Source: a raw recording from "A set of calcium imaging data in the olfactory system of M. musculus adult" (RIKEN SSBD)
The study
Two-photon GCaMP imaging in living adult mice at several stages of the olfactory system (sensory neuron cell bodies, their axon terminals in glomeruli, mitral/tufted cells), comparing activity during nasal airflow and during odors at several dilutions.

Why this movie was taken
It is one of many trials, not chosen for what it shows. The mouse is tracheotomized, with artificial sniffing, one cycle per 0.6 s (inferred). The olfactory bulb is filmed; the GCaMP3 signal is from mitral/tufted cells, probably their dendrites in glomeruli (inferred). Odor: ethyl hexanoate 1:100 (inferred from the file label) for 12 s. Onset was not recorded; about 55 s is inferred from sampled trials of the series, so offset would be near 67 s. Both panels show the same 346 x 24 µm strip, 0.66 µm per displayed pixel. Top: fluorescence, gray, lightly smoothed. Bottom: dF/F against the mean of 48-53 s, blurred by 4 µm: black no change, red +30%, yellow +80%, white +150% or more, blue -25%, cyan -50%. 293 frames, 0.096 s apart, each the mean of 3 scans, cover 48.0-75.9 s of an 81 s recording. Motion, bleaching and detector offset are not corrected.

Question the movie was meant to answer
Does calcium in this strip change around the odor period or with the sniff cycle, and if so where, when and in which direction?

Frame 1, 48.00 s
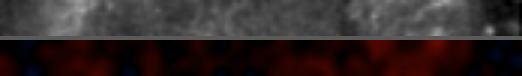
The strip crosses the input layer of the olfactory bulb, where mitral and tufted cells probably spread their dendritic tufts inside glomeruli. In mice, each glomerulus collects axons from sensory neurons that share one odorant receptor. These axons release glutamate onto the tufts, while periglomerular and other interneurons inhibit both sides. When the tufts depolarize, calcium enters and GCaMP3 brightens; a drop below baseline that outlasts a sniff would suggest that inhibition or lost input has reduced ongoing firing. In other work, airflow alone drives sensory axons in about half of glomeruli [PMC13116878], so artificial sniffing every 0.6 s can drive the bulb without odor. Ethyl hexanoate, expected near 55 s, tests which tufts add to, lose or retime that activity.

At present the circuit is in its airflow-only state, with modest ongoing calcium. Two brighter patches of neuropil, one with fine threads and puncta, are probably dense tufts, perhaps separate glomeruli; the dimmer stretch between them holds less indicator or lies out of focus. The dark end beyond the threaded patch may be a vessel or a gap in expression. The threaded patch sits only about 6% above its own baseline mean, and the other patch about 2-3%. This could be one phase of a sniff-locked rise or spontaneous activity, and a single frame cannot separate these from noise.

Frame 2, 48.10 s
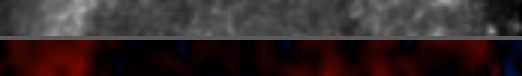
The circuit is still in its airflow-only state, but its two tuft-rich patches are moving in opposite directions. Calcium in the smoother patch climbs from about 2% to 9% above its baseline mean within a tenth of a second, across the whole patch, while the threaded patch slips from about 6% to 3-4%. A uniform change in brightness cannot explain both.

Sensory axons may be depolarizing the smoother patch's tufts just as input to the threaded ones begins to wane; in other work, glomeruli differ in their timing within the sniff [PMC8059884]. The threaded patch's small loss is slow enough to be calcium leaving: GCaMP3 signals decay over roughly 0.2 s in heart muscle cells [PMC4630588], so a drop of 2-3% of total fluorescence in 0.1 s needs no tissue movement, although noise is of similar size. A sniff-driven signal should return in the same patch about every 0.6 s; one step cannot show that.

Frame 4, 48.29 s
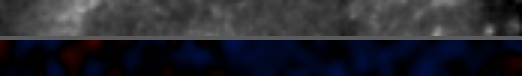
The tufts lose the small calcium elevation they carried a moment ago, and the strip settles at or slightly below its baseline mean. The order differs between patches: the threaded neuropil was already at baseline by 48.19 s and about 3% below it by 48.29 s, while the smoother patch stayed roughly 7% up until 48.19 s and only then fell to zero. This lag fits the idea that the two follow different sniff phases, with sensory input waning between airflow pulses, but no cycle has yet repeated.

The smoother patch lost about 7% of its fluorescence in 0.1 s. GCaMP3 can follow such a fall if the tufts hold some calcium even at rest, because the dip then eats into that resting signal. The part of the dim stretch next to the threaded patch also dipped by a few percent, so a shared input trough or slight tissue movement may add to it. A shallow drop below baseline need not mean inhibition here, because that mean averages sniff peaks and troughs.

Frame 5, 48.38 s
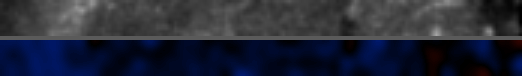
The tufts of the smoother patch keep losing calcium signal, passing from near baseline to about 7% below their 48-53 s mean. The fall spans the whole patch and erases the faint remnant left at 48.29 s, so it is more coherent than pixel noise. It comes about 0.3 s after that patch was elevated, half an airflow cycle, which suits a trough between pulses: sensory axons probably release less glutamate, and the tufts clear calcium faster than it enters. Interneuron inhibition could deepen the trough, but this signal cannot separate it from weaker excitation.

The threaded patch is in a trough too, but a shallower one that began sooner: it holds about 3% below its mean, deepest along the edge facing the dim stretch, having reached that level a tenth of a second ago. The dim stretch lies 3-4% down as well. The strip may therefore share one waning of airflow input, with the smoother patch's tufts most strongly modulated and slightly later, although local tissue movement could still contribute. If the smoother patch follows the sniff, it should brighten again near 48.7 s.

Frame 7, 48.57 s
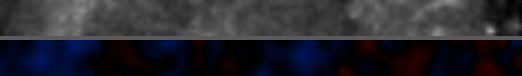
The smoother patch's tufts pass the bottom of their dip and begin to recover, while the threaded patch has already returned to its baseline mean. The smoother patch falls a little further until 48.48 s, to about 10% below baseline, then regains half of that loss by 48.57 s. Over the same interval the threaded neuropil climbs from about 3% below to just above its mean, with a few spots some 4% positive.

The threaded patch was elevated at 48.00 s, so a weak return nearly one airflow cycle later, again ahead of the smoother patch, is what a sniff-locked input with a phase difference would produce: sensory axons probably begin releasing glutamate again in its glomerulus first. The rise is patchy and close to the noise, so this is a hint, not a repeat. The dim stretch beside the threaded patch is still several percent low, so the recovery is not uniform along the strip.

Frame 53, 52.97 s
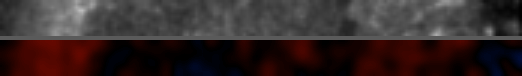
The tufts keep a steady airflow-driven rhythm, with no net change in state before the expected odor. Since 48.57 s the smoother patch has risen and fallen with every 0.6 s cycle, peaking 6-15% above its mean and sinking to about 10% below. In the latest cycle it falls to about 9% below near 52.7 s, then climbs to 10% above by 52.97 s. The threaded patch follows the same beat more weakly, about 4% either side of its mean, and turns positive near 52.8 s, about 0.1 s ahead. The dim stretch swings by only 3-5%.

Such regular recurrence makes noise an unlikely cause and strengthens the case for sniff-locked input: airflow probably activates both sets of sensory axons, more strongly or with better calcium readout in the smoother patch, and at slightly different phases. Nearly the whole strip dips near 52.6 s, so a shared input trough or slight airflow-locked movement may contribute; the lag between patches, and the sharp edge of the strongly modulated one, are harder to explain by a uniform shift.

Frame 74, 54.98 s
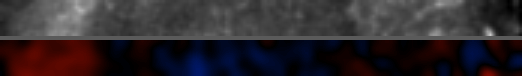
The tufts complete more airflow-locked cycles, but the smoother patch ends the last one out of step. At 54.40 s nearly the whole strip is a few percent below baseline. The threaded patch recovers by about 54.5 s while the smoother patch is still roughly 8% down; the smoother patch then rises to about 11% above baseline at 54.7-54.8 s. This repeats the earlier order and supports sensory input reaching the two patches at different sniff phases.

After falling to near baseline at 54.88 s, the smoother patch rises again to about 10% by 54.98 s, although it was below baseline at this phase at 48.38 and 54.40 s. The dim stretch goes slightly negative and the threaded patch stays near its mean, so a uniform brightness change does not explain it. Early odor-driven glutamate release is possible, but one off-phase frame could be variability; staying high through the next trough, near 55.1 s, would be stronger evidence. A bright punctum at the dark end gains signal beside a loss, suggesting that a sub-micrometer tissue shift also contributes there.

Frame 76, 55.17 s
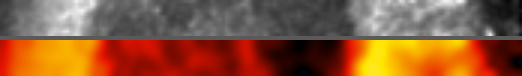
The tufts switch from airflow rhythm to a strong odor-like response. Calcium signal in both patches jumps to nearly 40% above baseline within 0.1 s, then by 55.17 s to about 60% in the smoother patch and 65% in the threaded one, whose most active part reaches 80%. Airflow cycles moved the smoother patch only about 10% either side of its mean and the threaded one about 4%, and a trough was due near 55.1 s. Threads and puncta stay in place, so movement cannot explain the rise. Sensory axons carrying the first ethyl hexanoate are probably releasing glutamate onto both sets of tufts.

The smoother patch's off-phase rise at 54.98 s now looks like the start of its response; the threaded patch started slightly later but drew level at once. Each rise fills its patch and stops near its edge, as expected of glomeruli, where shared input and electrical coupling recruit sister cells together. The dim stretch follows about 0.1 s later, to about 20%, except beside the threaded patch. That gap argues against simple light spread from the threaded patch and suggests weaker, later-driven neuropil.

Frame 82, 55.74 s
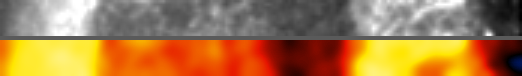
The odor response now spreads to three populations of tufts with different time courses. The threaded patch peaks near 80-95% at 55.26 s, sinks to about 50-60% by 55.55 s, then returns to 80-90% by 55.74 s. That rebound, roughly 0.5 s after its peak, suggests each airflow pulse renews sensory glutamate release there. The smoother patch instead climbs to about 95% and holds, so its input probably outlasts each pulse, or calcium and slow GCaMP3 signals summate.

The dim stretch reaches 60-75% at 55.36-55.45 s, with puncta and fine processes brightening, then relaxes to about 45%. This corrects my view of it as weakly driven: it probably contains tufts of its own, activated later. The zone bordering the threaded patch rises to only about 30% and falls back to 10-15%, peaking with the dim stretch rather than with the threaded patch, so it may carry diffuse signal from that neuropil. Waning input or interneuron inhibition could end these transients. Slight focus shifts may contribute, but the smoother patch's plateau argues against a uniform brightness change.

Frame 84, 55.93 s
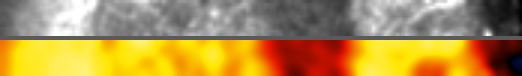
The middle stretch's tufts are driven again by what is probably the second odor-laden airflow pulse. Their calcium signal climbs from about 45% to 55-60% at 55.83 s and 70-80% by 55.93 s, while puncta and fine processes brighten in place. This comes about 0.5-0.6 s after their first peak, close to one airflow cycle, and again follows the threaded patch's rise by 0.1-0.2 s. The repeated order suggests that each pulse renews sensory glutamate release onto these tufts, at a later sniff phase. The response already matches or slightly exceeds its first peak, probably because new calcium adds to a signal that had not fully decayed; inhibition has not reduced it so far.

The smoother and threaded patches stay near 85-95%, so a uniform focus shift does not explain the selective rise. The zone bordering the threaded patch gains only to about 20%, mostly by 55.83 s, and then levels off. Its rise beside a steady threaded patch again fits diffuse signal from the middle stretch, or weak input of its own.

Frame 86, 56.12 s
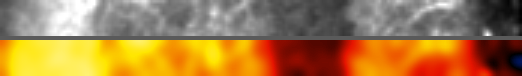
The threaded patch's tufts begin to relax after the second odor pulse, while the smoother patch's tufts stay active close to 100% above baseline. The threaded patch slips from about 80% to 65% by 56.03 s, then to about 50% by 56.12 s, with its thread still in place. It reached the same low at 55.55 s, about one airflow cycle earlier, so its sensory input probably wanes between pulses. This loss, about a third in 0.2 s, is plausible for GCaMP3 decay once calcium entry drops; interneuron inhibition could help but is not required.

The middle stretch rises slightly to 78% at 56.03 s, then eases to about 70%, again later than the threaded patch. The smoother patch's steadiness still suggests input that outlasts each pulse, summation, or an indicator approaching its ceiling there.

The bordering zone barely changes until 56.03 s and falls from about 22% to 16% by 56.12 s, in step with the middle stretch. Its signal can therefore still be diffuse light from the middle stretch, or weak input of its own at the same sniff phase.

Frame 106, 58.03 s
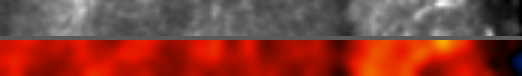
The tufts move from the strong onset response to a smaller one that differs between populations, although the odor is probably still present. The smoother patch loses most: its 90-95% plateau is gone, and during the latest airflow cycle it drifts from about 40% to 25-30% with no clear new pulse. The threaded patch still pulses, reaching 70-80% near 57.6 s, falling to 30-35% by 57.94 s, then starting up again. The middle stretch follows 0.1-0.2 s later, but peaks at only about 45%.

Because neighboring tufts still respond, odor loss or a uniform brightness change is unlikely. Receptor adaptation, or interneurons suppressing sensory axon release or the tufts, could each quiet the smoother patch selectively.

The bordering zone now swings from about 5% to 40%, more than at onset, while the middle stretch swings less, and a dimmer gap separates it from the threaded patch. Diffuse signal therefore no longer suffices; it probably contains tufts with their own, late-phase input.

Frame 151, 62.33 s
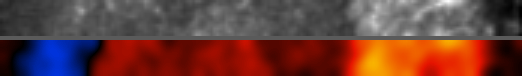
The tuft populations part ways while the odor is probably still present: the bordering zone's tufts are recruited late and strongly, and the smoother patch's tufts go from excitation to sustained suppression. The bordering zone's pulses grow to about 55% at 58.3 s and 67% at 58.9 s, as high as the threaded patch or higher, stay near 60% until 60.1 s, then fade to about 20%. Growth over several sniffs suggests slowly building input or disinhibition, and signal this large cannot be light from its weaker neighbor, the middle stretch.

The smoother patch crosses its baseline near 59 s and by 62.33 s averages about 13% below it, 15-20% in its core, with pulses shrunk to a fraction of their airflow size. Interneurons may be inhibiting these tufts, or strongly driven sensory neurons may have adapted or entered depolarization block and lost even their airflow response. Other work supports both: mitral/tufted suppression usually accompanies less glutamate [PMC8059884], yet it persists when presynaptic GABA-B inhibition is blocked [PMC8578712]. Calcium alone cannot separate these.

The threaded patch still swings between about 20% and 50%, and the middle stretch follows about 0.1 s later at 12-30%, so bleaching or a general focus shift does not explain the suppression. The suppressed area is about 45 µm wide, consistent with one glomerulus.

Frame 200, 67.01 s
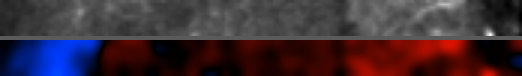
The tufts have kept the same division for another eight or so airflow cycles: each pulse still excites the threaded patch, while the smoother patch remains suppressed. The middle stretch and bordering zone wax and wane in between, climbing together to about 35% and 40% near 63.1-63.8 s, sinking by 65 s to pulses of 10% or less that start near baseline, then recovering to about 20% at 66.7 s. The threaded patch's pulses hold steady throughout, so odor delivery has not faltered; changing local excitability or inhibition probably sets how strongly these two zones answer each pulse.

In the latest cycle the threaded patch rises to about 45% at 66.54-66.63 s and falls to roughly 15% by 67.01 s, and the middle stretch peaks near 18% about 0.1 s later. The smoother patch lies 17-20% below baseline, about 25% in its core and deeper than before, with almost no pulse. Such persistence fits either continuing inhibition or silenced sensory axons. A punctum at the dark end has brightened beside a loss, so slow tissue drift contributes there.

Offset is expected about now. The low signal at 67.01 s is close to an ordinary trough, with the next rise only just due, so it does not yet show that the odor has gone.

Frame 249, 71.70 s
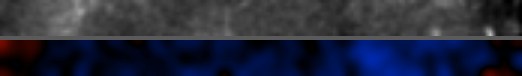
The odor response has ended, and the tufts have largely swapped states. The threaded patch gives its last odor pulse at 66.6 s, passes below baseline at 67.4 s, and now stays about 9% below it with no clear pulse, although airflow moved it by about 4% before the odor. The middle stretch and bordering zone sit about 4% low. The smoother patch recovers from about 20% below to roughly 9% below around 68-70 s and near baseline by 71.3 s, while its airflow swings grow again: 2% up at 71.3 s, 6% down at 71.5 s. These swings peak about 0.25 s earlier in the sniff cycle than before the odor, or equivalently about 0.35 s later.

Airflow has therefore regained some hold on the smoother patch's tufts, but at a new phase, which simple return of the old input would not give; changed sensory timing or inhibition locked to the sniff could. Its recovery also makes bleaching or lasting drift an unlikely cause of its earlier suppression.

The threaded patch's undershoot may reflect adapted sensory neurons that no longer respond to airflow, or lingering inhibition. It appeared within about a second of offset and has not deepened since, unlike progressive bleaching, although bleaching hidden beneath the odor response could contribute.

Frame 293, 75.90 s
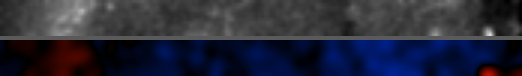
The smoother patch's tufts have moved from suppression to a sustained elevation with a weaker airflow swing on top, while the threaded patch's tufts remain low. From about 72 s the smoother patch averages some 12% above its pre-odor mean and its peaks reach 17-23%, highest near 74.3 s. The pulses themselves are smaller than before the odor: each sniff now moves the signal by roughly 13% from trough to peak, against about 20% before. In the final cycle it climbs from 9% at 75.23 s to 19% at 75.52 s, then falls to 4%. Its peaks still come at the shifted sniff phase.

The higher level is therefore mostly tonic calcium, not a stronger response to airflow. Ongoing glutamate release may have increased, tonic inhibition of axons or tufts may have weakened, or the tufts may be rebounding after inhibition. Slight focus change could add to a steady offset, but not to the shifted phase.

The threaded patch stays about 5-11% below baseline, with airflow swings less than half their earlier size, and the middle stretch 1-5% below. Lingering inhibition, adapted input or local bleaching remain possible. With airflow continuing, the circuit has not regained its original balance about 9 s after the inferred offset.

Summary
In the olfactory bulb, sensory axons release glutamate onto mitral and tufted cell tufts, interneurons restrain both, and calcium entry brightens GCaMP3. From 48 to 54.9 s, airflow alone moved two tuft-rich patches, probably separate glomeruli, every 0.6 s: the smoother one by about 9% either side of its mean, the threaded one by about 4% and 0.08 s earlier. Near 55 s, the inferred odor drove them to about 100% and 80% within 0.6 s. A middle stretch followed about 0.1 s later, and its calcium rose and fell with successive airflow pulses.

The populations then diverged. The bordering zone, only 30% up at onset, reached 67% at 58.9 s before fading and partly returning. The smoother patch fell through baseline near 59 s and lay about 20% below it by 66 s. The threaded patch kept pulsing until 66.6 s, and the middle stretch reached baseline by about 67.3 s. Afterwards the threaded patch stayed about 8-10% low, while the smoother patch recovered to an average of 12% above baseline, with peaks up to 23%.

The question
Yes for the odor period: calcium changes, in both directions. All tuft regions rise from about 55 s (55.17, 55.74 s); the smoother patch then falls below baseline (62.33, 67.01 s) while the others stay excited. The kymograph, which samples the middle stretch, shows an abrupt onset, repeated pulses and a return to baseline near 67.3 s, matching the inferred odor window.

Yes for the sniff cycle too. Before odor the rhythm is clear in the smoother patch, present but small elsewhere, and far larger than the measured lateral tissue motion would suggest, although motion in depth was not measured. During odor the threaded patch swings most. Without a recorded valve or airflow signal, phase is only relative. A second trial of the same strip repeats the onset, the suppression, the lags and the later elevation, but no odor-free trial was available, and calcium alone cannot separate inhibition from lost input.

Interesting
1. The smoother patch went from excitation to suppression, then to a raised level with smaller airflow pulses than before odor, peaking about 0.25 s earlier in the cycle (or 0.35 s later). Both trials show this. Other work ties such suppression to reduced glutamate [PMC8059884] or to feedforward inhibition [PMC8578712]; I am confident of the sequence, not the mechanism. Imaging sensory terminals and tufts together, and blocking GABA receptors, would test it.

2. During odor the threaded patch led the middle stretch, by 0.2 s at onset and about 0.1 s later on; the bordering zone peaked with the middle stretch at first and slightly after it from about 60 s. Different receptor affinities or local circuits could set sniff phase, which may carry odor information. I am fairly sure of the order; faster imaging with recorded airflow across dilutions would show whether the lag depends on concentration.

3. The bordering zone's pulses waxed and waned over seconds while the threaded patch's stayed steady. In the other trial the zone peaked at under 30%, mostly after 60 s, and kept pulsing past offset, so this slow change is not fixed to odor timing. Disinhibition or a fluctuating local state is possible; repeated trials and sparse labeling of interneurons would test it.

